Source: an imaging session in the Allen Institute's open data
# Cells that fire when the picture goes away: a division of labour in layer 2/3 of mouse visual cortex

In this mouse's primary visual cortex, the busiest neurons were ones that vision switched off. A scattering of large, bright cells fell quiet whenever moving stripes appeared and started again when the screen went blank. They were most active when the mouse ran with nothing to look at. Among them sat their opposites: a few ordinary-looking cells that were almost always silent, yet answered one kind of coarse, moving pattern nearly every time. Both kinds were concentrated at one of the two depths imaged. A much larger group, found at both depths, answered its preferred patterns only now and then.

One genetic label thus covered at least three ways of behaving. The bright cells are the most striking and also the least secure, because their appearance may reflect an excess of the calcium indicator.

## The circuit and the experiment

Layer 2/3 receives visual signals largely through layer 4, combines them with input from other cortical areas, and passes the result on. Its excitatory neurons fire sparsely and are held in check by local inhibitory cells. Here the calcium indicator GCaMP6f was targeted to excitatory neurons of the upper layers through the gene Cux2. Activity is given as the percentage rise in a cell's fluorescence above its baseline, or as firing estimated from it.

A female mouse, nearly five months old, was head-fixed on a running disc with no task. A two-photon microscope followed 673 cells for 68 minutes, about eleven times a second, at four sites and two depths per site. The focus drifted by 11 to 30 µm in three of these eight planes. The mouse first saw ten minutes of small striped patches and ten seconds of blank screen. Then came 1,500 large drifting gratings: 100 combinations of four directions, five stripe widths and five temporal frequencies, each shown 15 times for one second, with 1.25 seconds of blank screen between. A final minute had no logged stimulus and was presumably blank.

Two features of the records matter. First, the logged stimulus times run one second late. Cells carried information about both patches and gratings a second before their listed onsets, and all times here allow for that. Taken as logged, excited cells would look suppressed and suppressed cells excited.

Second, the depth labels appear to be reversed. Two of the planes listed at about 230 µm show the fine fibres and scarce cell bodies typical of the border with layer 1, while their partners listed at 130 µm are packed with cells. I follow the anatomy and call the first set the upper tier (207 cells, 175 of them from two sites) and the second the lower tier (466 cells). The differences between tiers are measured, but which lies on top is an inference.

The standard results held. The patches revealed receptive fields in 22% of cells, and the four sites looked at different places spread over about 60 degrees of the visual field. Forty-six percent of cells were tuned, meaning that they distinguished among the gratings. Averaged over all gratings, 26% were excited and 15% suppressed. Forty percent showed none of these grating effects.

## 1. Gratings switch off the most active cells

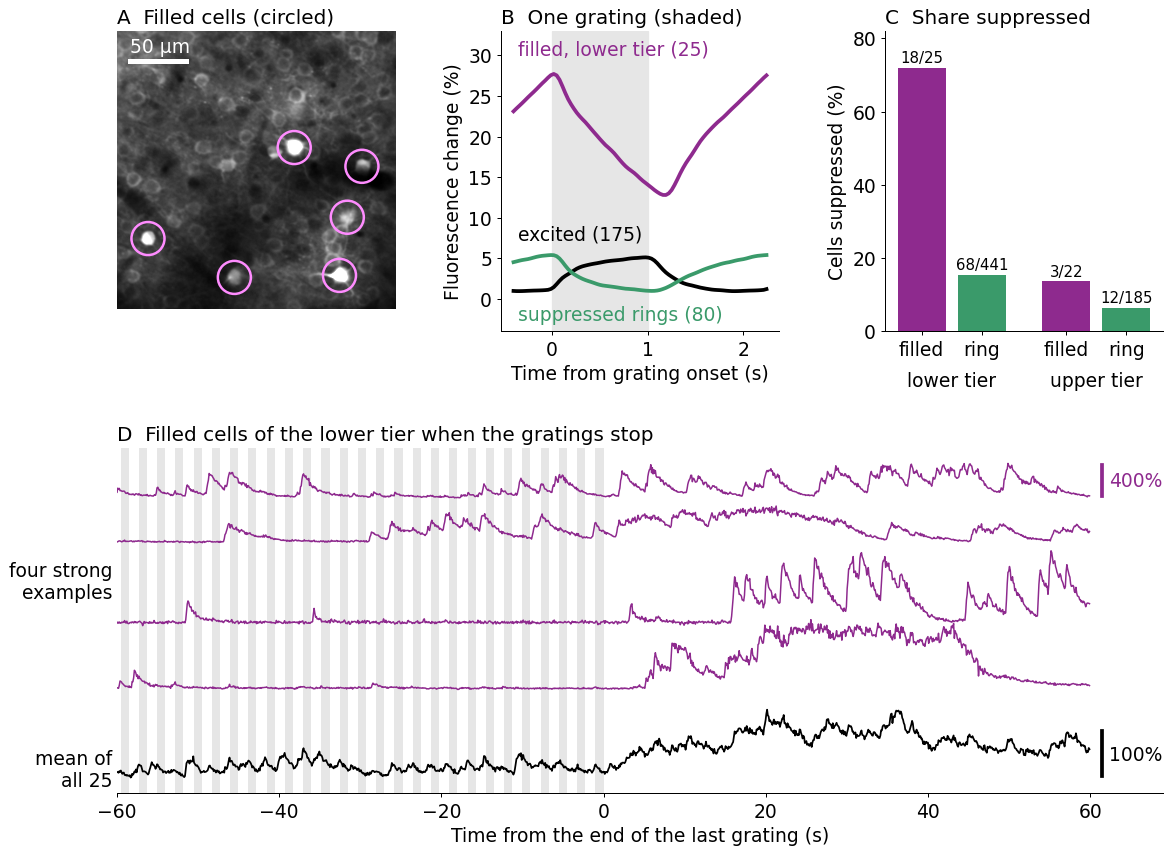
Most labelled neurons look like rings, because the indicator stays out of the nucleus. Forty-seven were instead filled, with a centre at least 30% brighter than the rim. The 25 filled cells of the lower tier were about 16 µm across, against 13 µm for the rings, and several had dendrites visibly radiating from the cell body (panel A). The typical one spent 13% of the session in clear calcium transients. The typical ring cell beside it spent about 0.1%.

Gratings suppressed 18 of these 25 cells, with examples at all four sites, compared with 68 of the 441 lower rings (panels B and C). The typical filled cell's estimated firing during a grating dropped to 13% of its rate in the gaps. The suppression was broad: every one of the 100 gratings lowered the group's activity, the finest stripes least. It did not even need a large stimulus. Small patches in the part of the visual field served by their site lowered activity in 11 of the filled cells and raised it in two.

Movement does not explain this. The mouse did brake slightly at each grating, by about 4 cm/s from 32 cm/s. But the filled cells' signal, averaged over the grating, lost 30% of its preceding level when the mouse happened to speed up and 32% when it slowed. It still lost 18% with the disc at rest. The suppression belonged to the cell bodies, not to the glow of surrounding fibres, and all 18 cells showed it in both halves of the session.

Being filled was neither necessary nor sufficient. Only 3 of the 22 filled cells in the upper tier were suppressed. And among the 34 most active rings of the lower tier, 19 were suppressed. The safer rule is that lower-tier cells with much ongoing activity tend to lose it when a pattern appears.

The likely mechanism is broadly tuned inhibition. Other work shows that large, high-contrast gratings recruit somatostatin interneurons, which inhibit layer 2/3 pyramidal cells (Adesnik and colleagues, Nature, 2012; Millman and colleagues, eLife, 2020). A cell that is already silent cannot reveal such inhibition in its calcium signal. The busy cells may therefore be exposing an influence that reaches many of their quiet neighbours too.

## 2. On a blank screen, those cells sustain their activity

When the last grating ended, the lower tier's filled cells climbed for about 20 seconds and stayed high (panel D above). Their mean signal rose from 24% in the last two minutes of gratings to 81% in the blank minute. No minute of the grating period had exceeded 39%. A few cells contributed heavily, but 20 of the 25 increased, and the median rose from 10% to 36%. The 80 suppressed ring cells did the same on a smaller scale, from 2.6% to 7.1%. The mouse was running more slowly than before, so extra speed was not the cause. A rebound from 56 minutes of gratings may contribute: in the short blank after the patches, only 11 of the 25 increased.

These cells therefore do more than mark the instant a stimulus disappears. The 25 filled cells, under 4% of the population, already supplied 37% of the summed fluorescence change during the last gratings, and 52% in the blank minute. Their signals are unusually slow, and their share of estimated firing was smaller, rising from 20% to 34%.

The population was no quieter without a stimulus. In the blank minute 165 cells produced clear transients, against about 185 in a late minute of gratings, yet total estimated firing rose by two-thirds. Of the 18 most reliable visual cells, described next, about 15 fired in a typical minute of gratings and only two in the blank minute. The other tuned cells, taken together, kept their average level of activity.

Spontaneous activity bore only a faint trace of visual tuning. Across pairs of cells at one site, similarity of tuning barely predicted joint activity on the blank screen (correlation 0.03). Shared trial-to-trial fluctuations during gratings predicted it somewhat better (0.10). Both exceed chance, although one minute gives noisy estimates that understate such links. Nor did the filled cells fire as a team: from gap to gap, pairs at one site correlated at only 0.02. They seem to be released together and then to burst independently, as expected if common inhibition lifts from cells that each have their own drive.

## 3. One tier holds the specialists and prefers coarse stripes

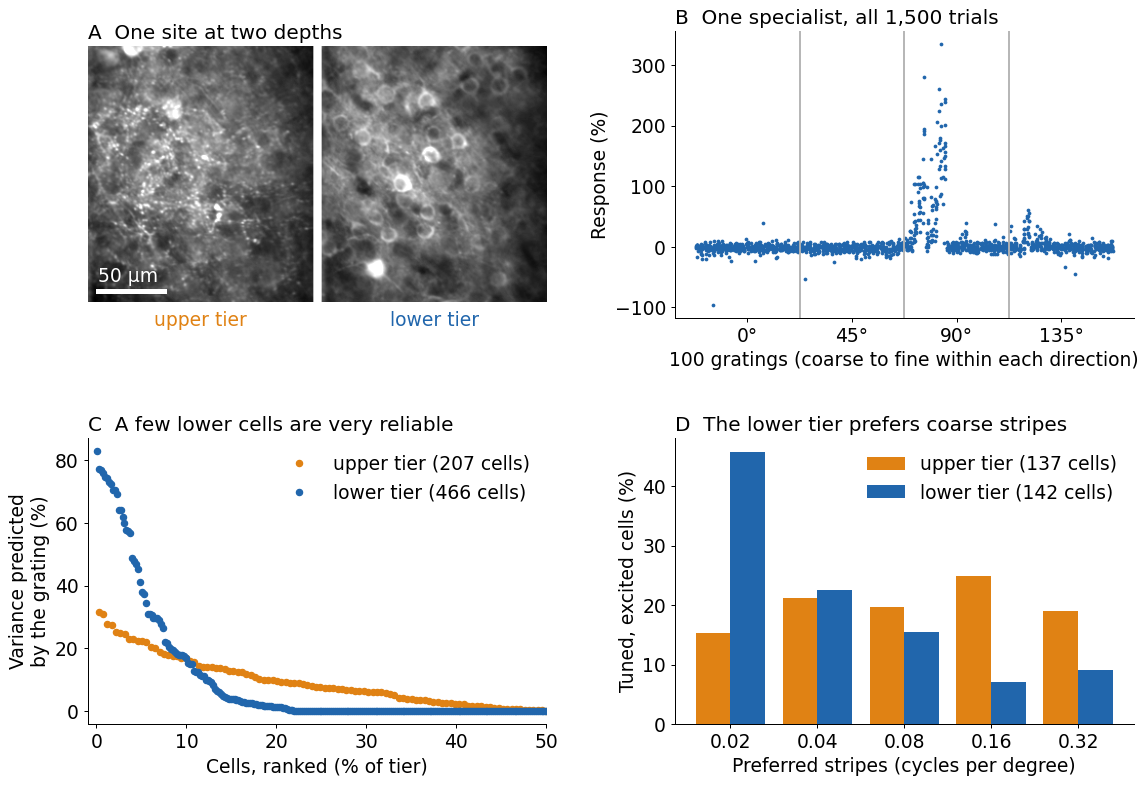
In the upper tier, 71% of cells were tuned, against 35% in the lower. That gap comes from silent and suppressed cells. About four in ten lower cells were nearly silent, against 6% of upper cells, perhaps because quiet cells are easier to find in the lower images. Half of the clearly active lower cells were suppressed, against a tenth of the upper. Among the remaining active cells, about 80% were tuned in both tiers.

The typical tuned cell was unreliable at either depth, with the identity of the grating predicting 5% or less of its response variance on held-out trials. The tiers parted at the top of the range. In 18 lower-tier cells the grating predicted more than half, reaching 83% in the best. No upper-tier cell exceeded 32% (panel C). All 18 specialists were rings, and every site had at least two. The typical specialist gave more than half its peak response to just four of the 100 gratings. It answered its favourite on every trial, roughly doubling its fluorescence, and ignored the same stripes turned by 90 degrees (panel B shows one). The lower tier kept this advantage when only running trials were considered.

The tiers also preferred different things. Among the 279 tuned cells that their preferred gratings excited, 68% in the lower tier preferred the two coarsest patterns, 0.02 or 0.04 cycles per degree, against 36% in the upper tier (panel D). Sixteen of the 18 specialists preferred those patterns, and 11 preferred rapid drift of 8 or 15 cycles per second. The median preferred speed was 200 degrees per second for specialists, 50 for the lower tier overall and 25 for the upper.

A plausible mechanism is that specialists receive strong, well-matched input from layer 4, enough to overcome the inhibition that silences their neighbours. Upper cells may depend more on a mixture of visual and non-visual inputs. That is a guess, and one published result cuts against my ordering of the tiers. In anaesthetised mice, the share of responsive cells rose with depth, from about half to over 80% within layer 2/3 (O'Herron and colleagues, eNeuro, 2020). That trend would fit the original depth labels better than my reading of the images does.

## 4. Each cell responds at its own pace

Among 95 well-driven cells, the time to reach half of the peak response had a median of 0.23 seconds. The fastest tenth got there within 0.10 seconds and the slowest tenth took over 0.53. Each cell, timed on its own preferred gratings, largely kept its rank, which correlated at 0.75 between separate sets of trials. Grating onset itself is known only to about a tenth of a second.

Lower-tier cells led, at 0.22 seconds against 0.28 for the upper tier. That would fit a signal spreading upward from layer 4. However, 60 milliseconds is far longer than one synaptic delay, and the lead vanished among cells preferring the coarsest stripes, though not for other widths. It more probably reflects how quickly firing and calcium build up in different cells than a simple relay.

The filled cells turned downward within about a tenth of a second of grating onset, as early as the excited cells turned upward. They began to recover about 0.17 seconds after the grating ended. Suppression thus arrives with the first wave of excitation and briefly outlasts the stimulus, as expected of inhibition driven by the visual input itself.

## 5. Running strengthens both sides

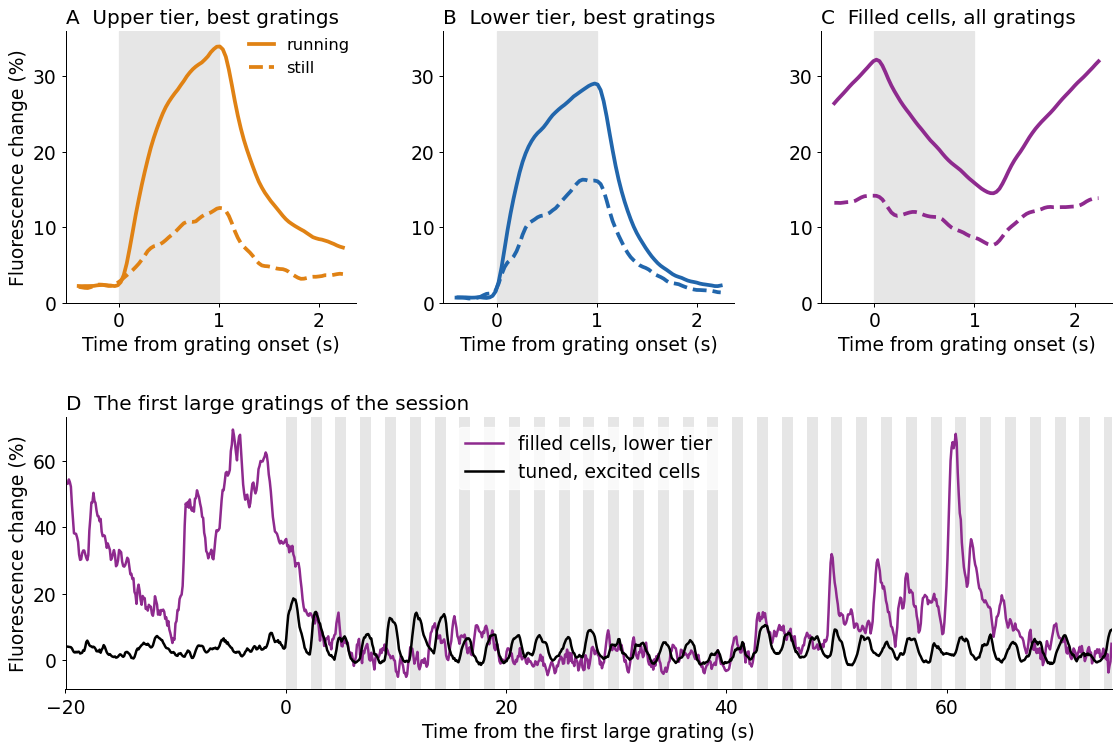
The mouse ran during 73% of the gratings, typically at 31 cm/s, and took five long rests. Running raised mean responses to preferred gratings from 7% to 24% in the upper tier, a factor of 3.4, and from 12% to 23% in the lower tier, a factor of 2.0 (panels A and B). Responses were larger during running in 246 of the 279 tuned, excited cells, while their activity just before the grating hardly changed. Each of the five rests showed the drop relative to the running around it, which rules out slow drift as the cause.

Larger visual responses during locomotion are well known (Niell and Stryker, Neuron, 2010). Here running also doubled the activity of the cells that vision suppresses. The filled cells' signal late in the gap was 29% during running and 14% at rest (panel C). Running therefore deepened the alternation between the two populations, strengthening one during the grating and the other after it.

A general increase in excitability, acting on whichever cells are not being inhibited, would produce this pattern. Running and arousal cannot be separated here, because no pupil measurement was available.

## 6. The first gratings tip the balance for most of a minute

The first ten large gratings of the session drew about three times the fluorescence response that the same gratings drew later during running, 8.7% against 2.9%. In estimated firing the factor was 2.2. No later run of ten trials showed so large an excess, and most of it was gone by the next ten.

The filled cells did the reverse (panel D above). From 5 to 40 seconds after the first grating they were nearly silent, even in the gaps. Their signal averaged under 2%, although the mouse was running at 26 cm/s. It recovered unevenly to 13% over the next few minutes and averaged 25% during running later in the session.

One process could account for both changes. If the excited cells drive the inhibition, then their early adaptation would loosen its hold on the filled cells. Surprise at a new kind of stimulus could also contribute. This transition happened only once, so the session cannot decide between them.

## 7. Many cells carry the stimulus, and the busiest report running

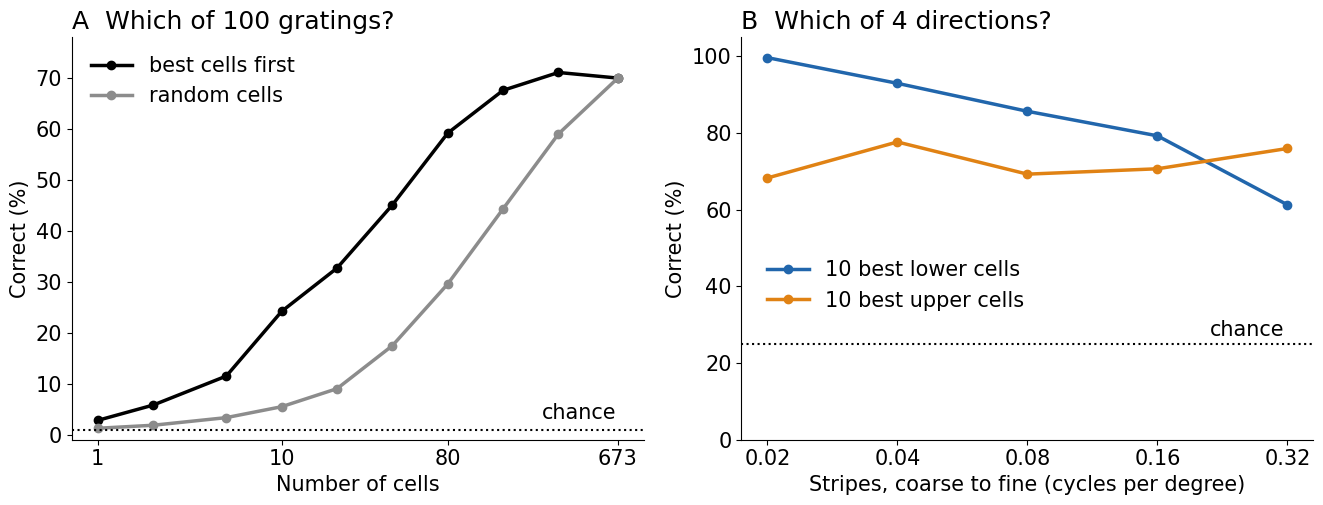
From a single trial, the whole population's estimated firing identified which of the 100 gratings had appeared 70% of the time, where chance is 1%. The 80 most informative cells, chosen on other trials, reached 59%, and 80 random cells 30% (panel A). Yet the message did not depend on the best cells. Without the 18 specialists the population still scored 68%. Without the best 80 it scored 59%, or 43% from fluorescence with all the glow of surrounding fibres removed. The suppressed cells together reached 18%, and the 25 filled cells only 5%: their activity says that a pattern is present, but little about which.

For the coarsest stripes, ten lower-tier cells were enough to report which of four directions was shown on 299 of 300 trials. The ten best upper-tier cells scored 68%. For the finest stripes the ranking reversed, with 76% for the upper tier and 61% for the lower (panel B). Running improved the message as well as its size. With equal numbers of trials, the fluorescence of tuned cells gave the direction correctly 81% of the time during running and 62% at rest.

The filled cells were informative about the animal instead. From their activity in one gap, the 25 of them distinguished running from rest with 83% accuracy, where chance is 50%. Twenty-five random cells scored 65%, and it took about 200 to match them. But the 25 most active rings did just as well, at 84%, so the signal goes with being busy rather than with being filled. A reader of this circuit could draw on a few well-chosen cells or pool hundreds of unreliable ones.

## What are the filled cells?

This session establishes their behaviour in one mouse, but not their identity. There are three candidates.

They may be pyramidal cells that compare movement with vision. Intracellular recordings have found layer 2/3 neurons in which visual flow and locomotion act with opposite signs (Jordan and Keller, Neuron, 2020). A cell excited by running and inhibited by visual motion would fire most when the mouse runs and the scene stays still, as these did. The stimulus was never coupled to running here, so that idea went untested.

They may be interneurons labelled by accident. Cells expressing vasoactive intestinal peptide are active during running and suppressed by high-contrast gratings, a response that was rare among Cux2 cells in the same study (Millman and colleagues, 2020). The resemblance is close, although the genetic strategy should favour excitatory cells.

Or they may be excitatory cells altered by the indicator. GCaMP in the nucleus is a recognised correlate of poor cell health (Dana and colleagues, PLoS One, 2014). The filled cells' signals were indeed slow, with fluctuations persisting about twice as long as in active rings. Indicator overload could well exaggerate their activity. It does not readily explain why equally slow filled cells in the upper tier were seldom suppressed, or why 80 normal-looking rings followed the same rhythm.

My best guess is that the filled cells are an amplified view of a real population. On that view, a blank screen does not put layer 2/3 to rest. It leaves the specialists silent and releases the cells that the pattern had been holding down.

